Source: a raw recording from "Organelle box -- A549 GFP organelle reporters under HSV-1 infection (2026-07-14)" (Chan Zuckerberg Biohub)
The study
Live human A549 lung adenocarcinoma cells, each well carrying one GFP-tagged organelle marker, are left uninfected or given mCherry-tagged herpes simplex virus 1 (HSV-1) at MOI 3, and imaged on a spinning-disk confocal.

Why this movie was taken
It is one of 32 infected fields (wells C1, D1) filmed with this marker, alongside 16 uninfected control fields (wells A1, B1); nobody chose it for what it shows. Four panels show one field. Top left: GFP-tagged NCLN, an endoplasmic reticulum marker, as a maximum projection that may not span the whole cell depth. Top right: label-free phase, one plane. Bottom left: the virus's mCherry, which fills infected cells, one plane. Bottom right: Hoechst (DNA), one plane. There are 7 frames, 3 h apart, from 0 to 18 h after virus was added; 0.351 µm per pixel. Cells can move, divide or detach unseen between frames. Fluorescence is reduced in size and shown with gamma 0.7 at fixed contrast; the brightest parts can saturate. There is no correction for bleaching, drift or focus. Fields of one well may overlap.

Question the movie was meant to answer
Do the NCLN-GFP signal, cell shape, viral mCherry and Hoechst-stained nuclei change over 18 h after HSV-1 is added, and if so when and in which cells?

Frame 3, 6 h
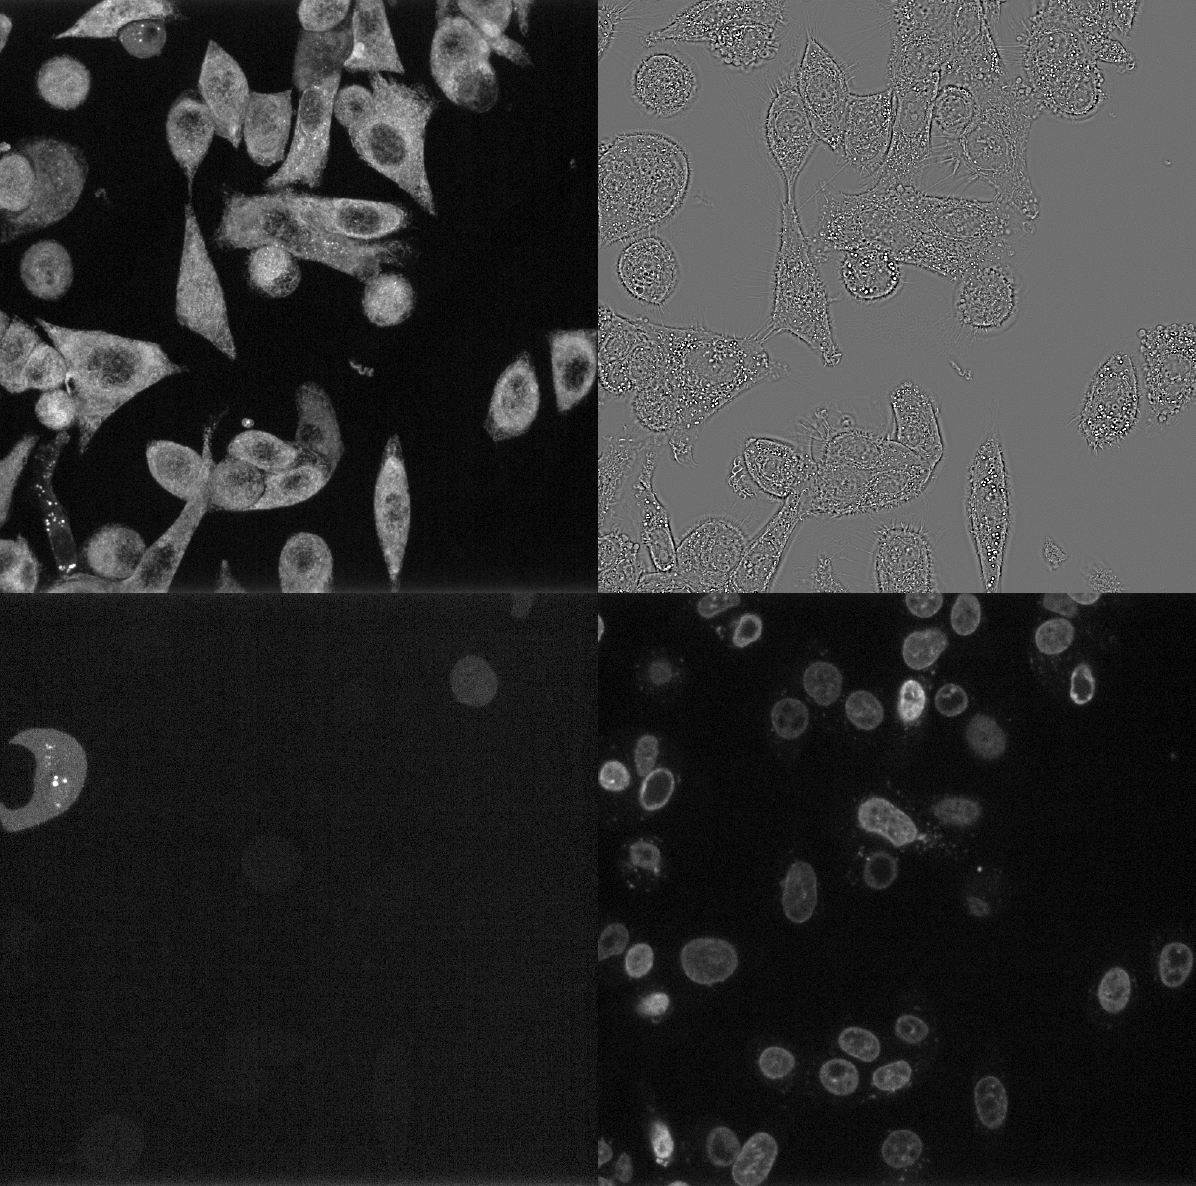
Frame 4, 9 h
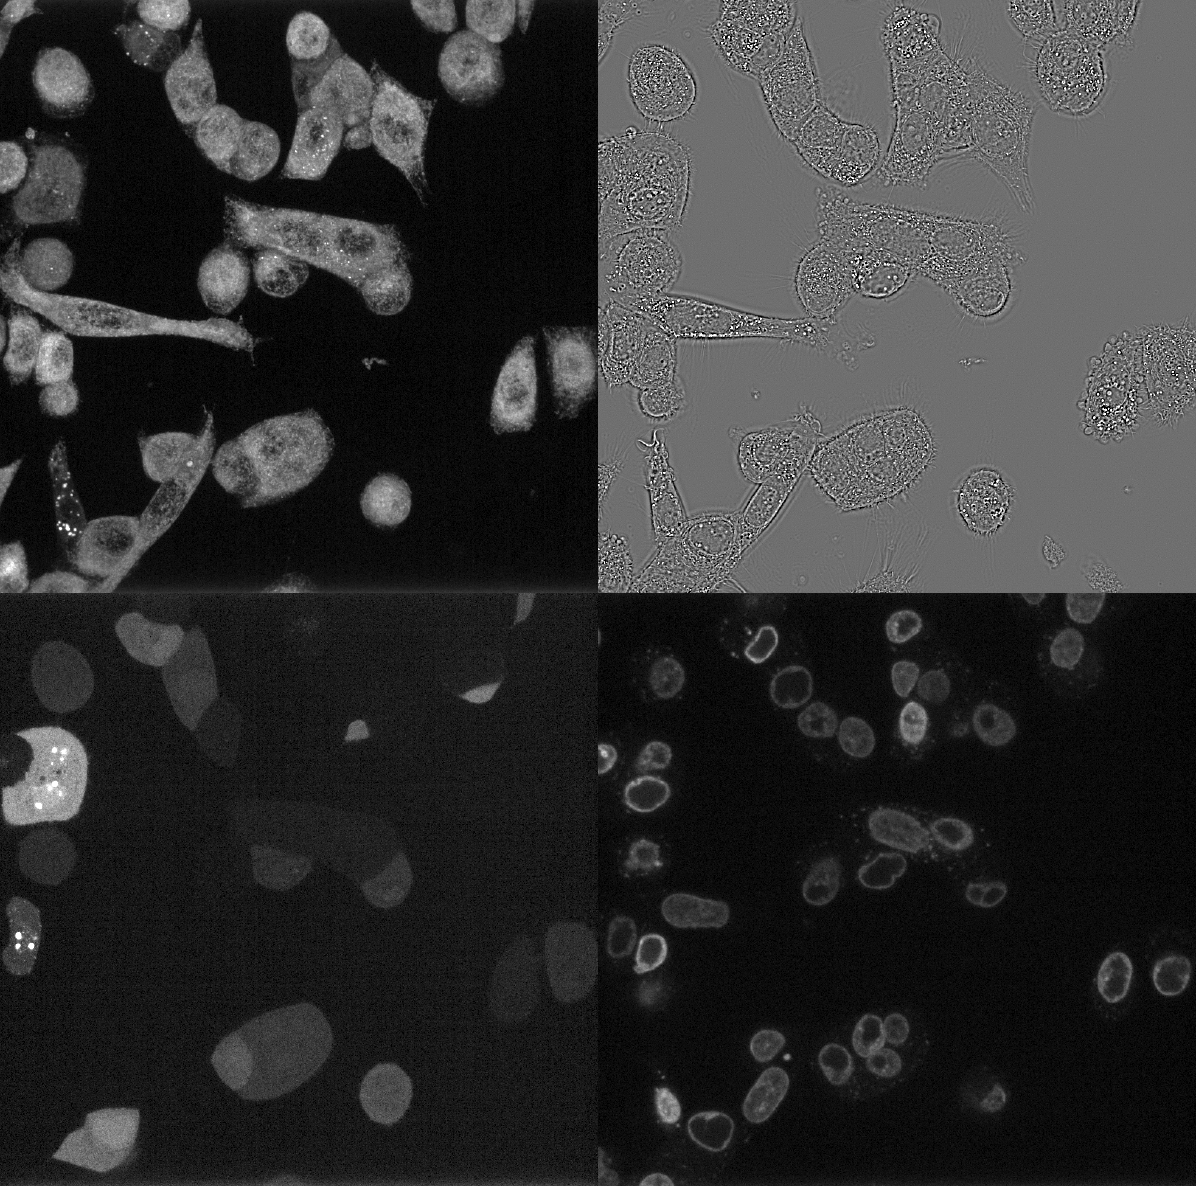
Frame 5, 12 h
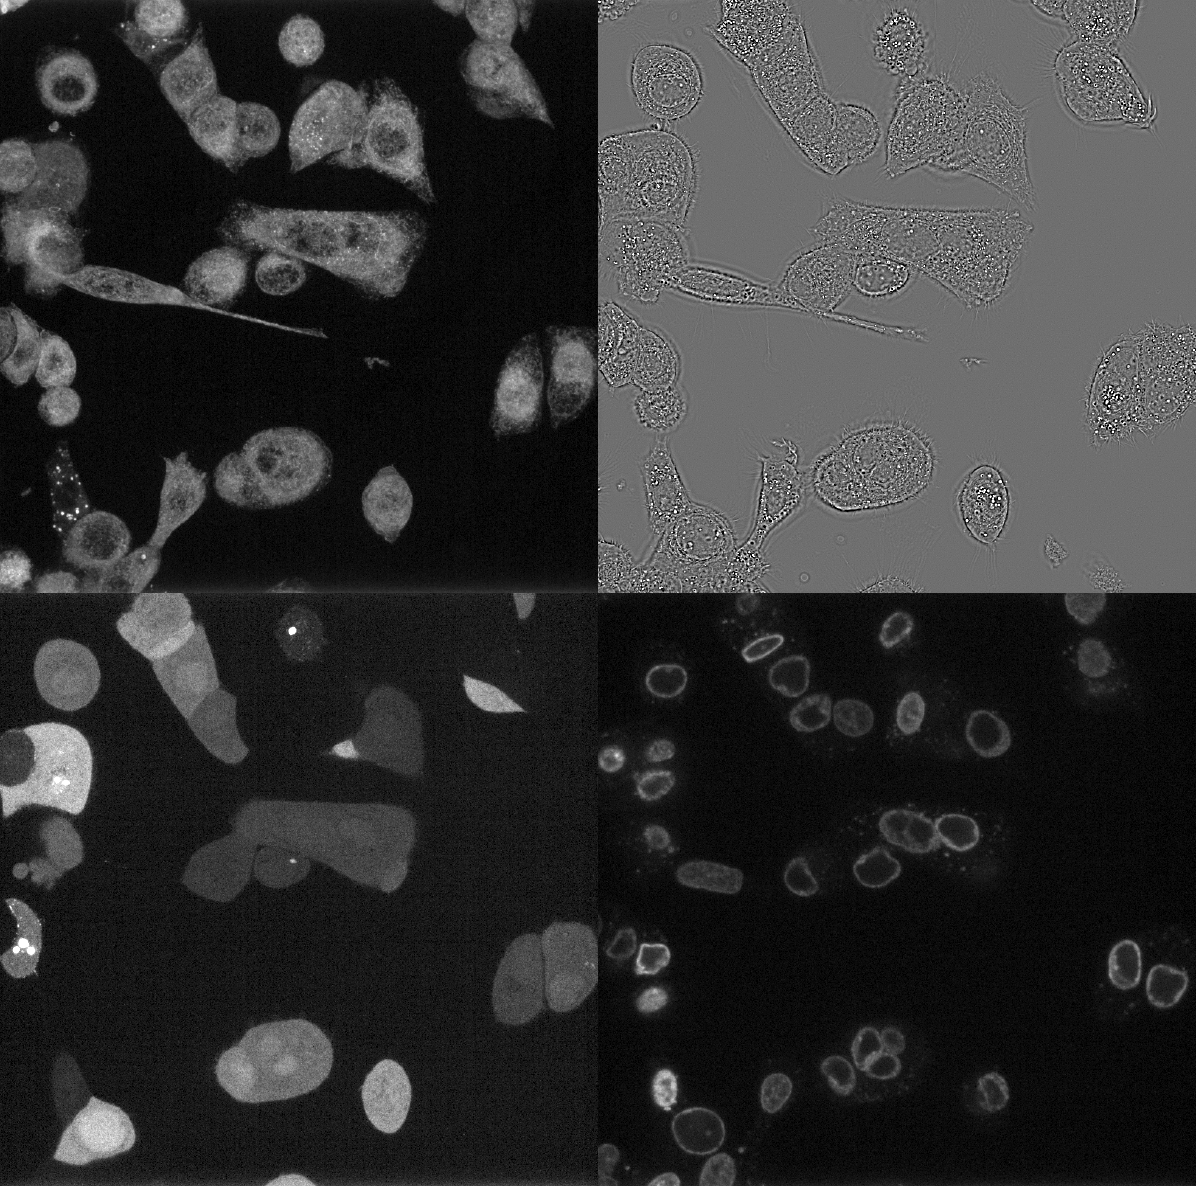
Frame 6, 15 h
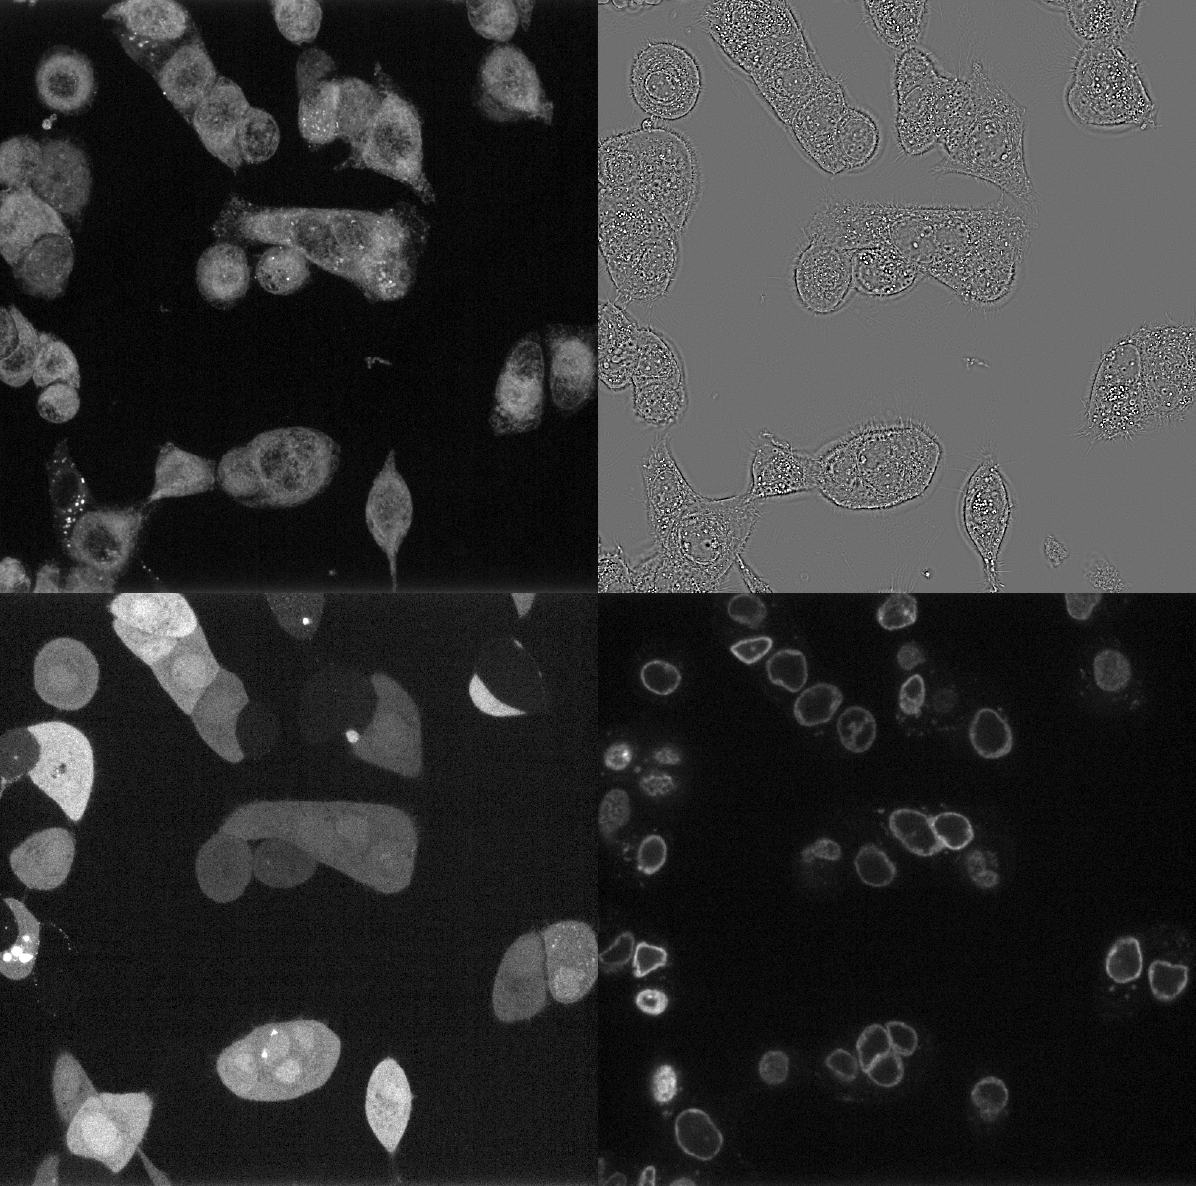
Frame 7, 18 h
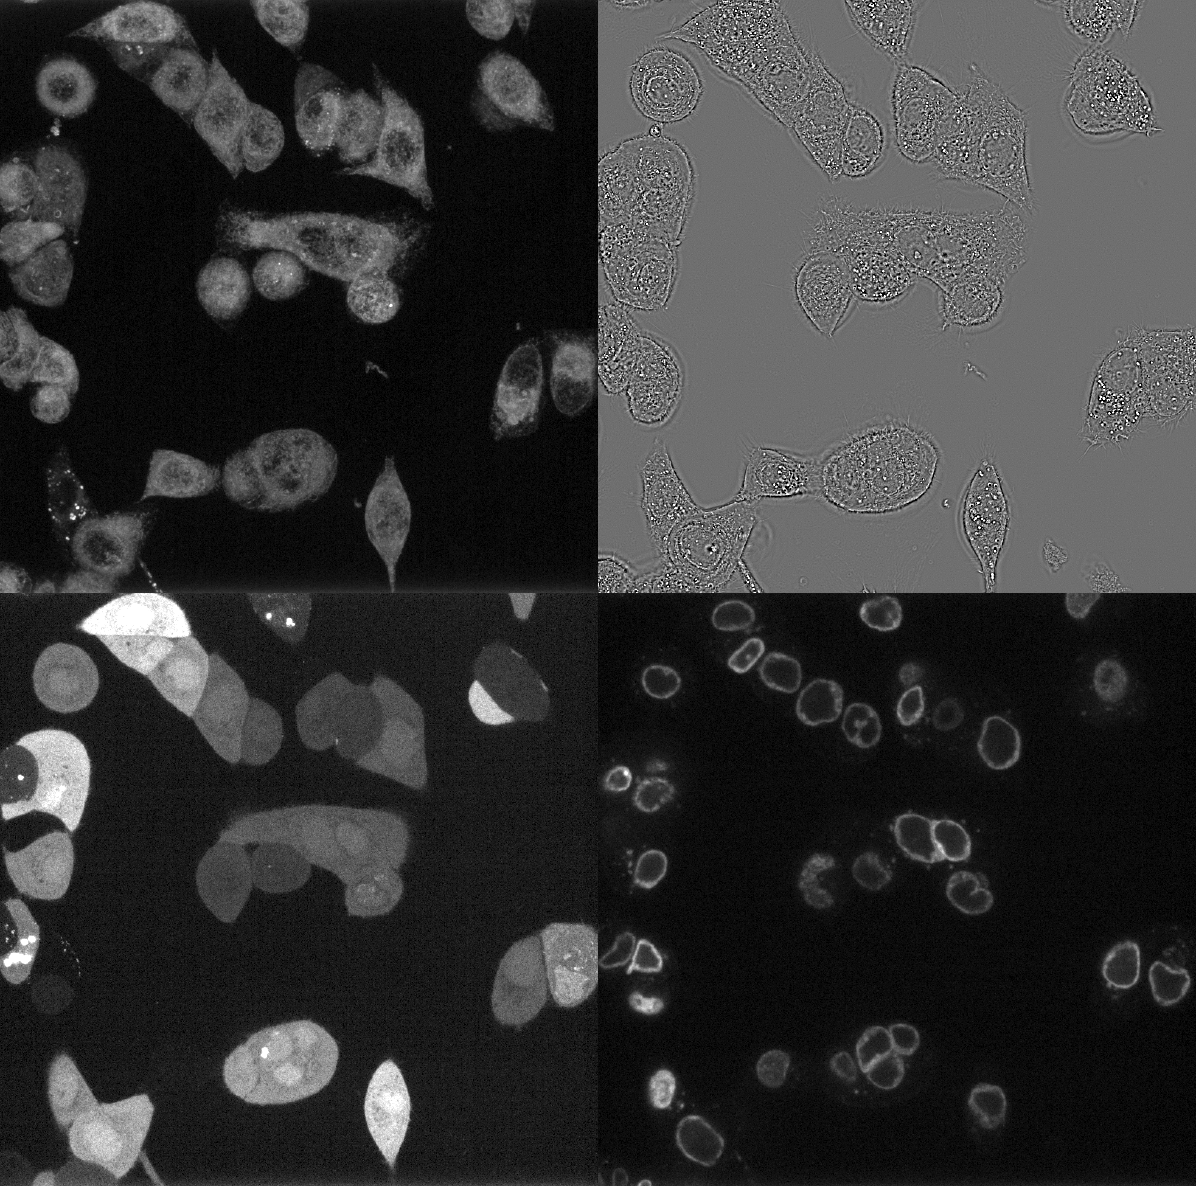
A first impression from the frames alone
Host chromatin moves to the nuclear rim before the viral reporter is clearly visible. The triangular cell goes from textured chromatin at 9 h to a Hoechst rim at 12 h with only dim mCherry. The chain-end cell hollows its nucleus at 15 h with mCherry barely above background and becomes clearly positive at 18 h. Expanding replication compartments are known to displace host chromatin, so an early nuclear phase hidden by reporter lag and maturation is one reading. Another is that some genomes replicate well while the reporter locus is expressed weakly. If general, scoring infection by mCherry misses infected cells that a Hoechst rim already reveals.

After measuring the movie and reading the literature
Nuclei hollow out while viral reporter is faint
In herpes-infected lung cells the host DNA is sometimes already pushed to the edge of the nucleus while the virus's red reporter is too faint to see easily, but measurement nearly always finds red signal by then: only 2 of 52 strongly rimmed nuclei that could be followed had a rim with no red at all.

The tests that would settle this cannot be run here: no viral protein is stained, and frames are 3 h apart.

HSV-1 replicates its DNA in nuclear compartments that expand and press host chromatin against the nuclear envelope. The first reader saw two cells in which this seemed to precede the viral reporter. The pixels bear the sightings out. The triangular cell has one Hoechst-poor hole at 9 h with marginal mCherry (2.1 units; uninfected maximum 1.65), then a full rim at 12 h with dim mCherry (22.9, later 49.3). The chain-end nucleus hollows around a chromatin island at 15 h with mCherry 7.1, then 37.1. Neither was hollow while truly red-negative. Focus is unlikely: the patterns persist, and no control nucleus-frame of 585 passes rim index 2, against 210 infected ones.

Is rim-first general? In four infected fields from two wells, tracked cells split 4 rim first, 23 same frame, 21 red first with mCherry scored near noise; 9/27/8 at a visible cutoff. A more sensitive hole index gives 9/34/8 and 25/16/4. The order follows the thresholds. A real lead of under 3 h remains possible, hidden in the ties. The red-first count is an upper limit because the rim index misses some hollow nuclei; the hole index mislabels 6 of 86 control tracks.

A practical warning survives, reduced. Of 52 tracked strongly rimmed nuclei, 14 were rimmed in some frame with mCherry below 15 units, at least one of them mistracked; only 2 of 52 were rimmed solely with mCherry in the control range. So judging red by eye can be late, whereas measured mCherry misses few. Conversely, only 32-36% of faintly red nuclei (3-15 units) pass the rim threshold, so a rim alone would miss many.

The two negative cells are a lead. One in field_C_1_7 is hollow at 9 and 18 h, less so between, with no mCherry from 9 to 18 h; one in field_D_1_11 is rimmed by 15 h, when that movie ends. Reporter silence, lateness or stress could each explain them.

The display's gamma and fixed contrast make dim mCherry look absent, which contributes to the impression; linearising removed this. mCherry and Hoechst are single planes, so projection did not create the rims, though sectioning hides some. Sparse frames create ties.

The record contains methods only. The nearest paper opened, PMC6832731, filmed Hoechst margination concurrent with ICP4 compartment growth; varying mCherry onset is known (PMC5671993). New here is only the cell-by-cell comparison with a cell-filling reporter. Verdict: a real observation, probably a known process seen through a dim or slow reporter.

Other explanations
1. Genuine general rim-first order (early nuclear phase hidden by reporter lag): about 15%. For: 25 of 45 cells rim first with the most sensitive hole index at 15 units. Against: near noise only 4 of 48 (rim index) or 9 of 51 (hole >1.98) do so, and ties dominate. It cannot be excluded, because ties could hide an order shorter than 3 h.
2. A minority of infected cells carry a silent, lost or very weak reporter: about 25% as cause of the two negative cells. For: field_C_1_7 nucleus near (168,480), rim index 3.7 at 9 h and 2.8 at 18 h, nuclear and surrounding cell mCherry at most 0.4 unit from 9 to 18 h; field_D_1_11 nucleus near (365,440), rim index 2.4 then 4.5 at 12-15 h, mCherry -0.1 then 0.6. Against: no viral protein stain; the first nucleus has rim index only 1.4 at 12 and 15 h and the cell is rounded; the second movie ends at 15 h, so its reporter may be merely late.
3. Focus or single-plane sectioning: about 5% for the named cells. They persist over 2-3 frames and their edge sharpness (0.38-0.56) lies within the control range (5th percentile 0.30, median 0.44). It does produce missed rims elsewhere.
4. Non-viral chromatin margination (stress, apoptosis): possible for the two red-negative cells, unlikely for the named cells, which become red.

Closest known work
NEAREST: PMC6832731 (passages opened): time-lapse of Hoechst-stained Vero cells with EYFP-ICP4 HSV-1; foci at 2 hpi, larger compartments around 4 hpi, chromatin relocated to the periphery as compartments expand; formation of one enlarged compartment and margination called concurrent. Same: live Hoechst margination. Differs: reporter marks the compartment itself, other cells. Left as new: cell-by-cell comparison of Hoechst rim with a cell-filling mCherry in A549.
PMC5671993 (passages opened): mCherry HSV-1 with Hoechst, onset differing by more than 3 h between cells; differs: no rim scoring in the passages read, nuclear CMV-driven mCherry.
PMC7948757 (passages opened): ICP0/gC reporters stage infection; chromatin displacement cited as known; no rim-versus-detection comparison in passages read.
PMC10374626 (passages opened): texture features predict infection in fixed cells; not live, other markers.
PMC6570482 (passages opened): ICP4-YFP onset and progression vary between cells.
PMC13757682 (passages opened): review; margination accompanies compartment growth.
PMC5378911, PMC5473834: abstracts only; margination at late infection.

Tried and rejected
Not runnable here: ICP4/ICP8 staining, a polymerase inhibitor, 15-30 min imaging, all 48 fields (6 opened). A first rim index (median ring / core) overlapped too much with controls and was replaced. Rim-positive, red-negative hits were inspected: several were fragmented, out-of-plane or overlapping nuclei, or a bright nucleus with a mild edge, and were discounted. Tracking is imperfect: one field_C_1_7 track jumps from mCherry 120.8 to 1.1 and is mislinked. The rim index misses some hollow nuclei, including some scored red-only or red-first, so red-first counts are an upper bound. The hole index gives 3 of 91 to 6 of 86 spurious control end-states. Scripts failed part-way in checks and were redone in 31 and 36. Searches for rim-based or reporter-silent detection of HSV-1 infection found no direct match.

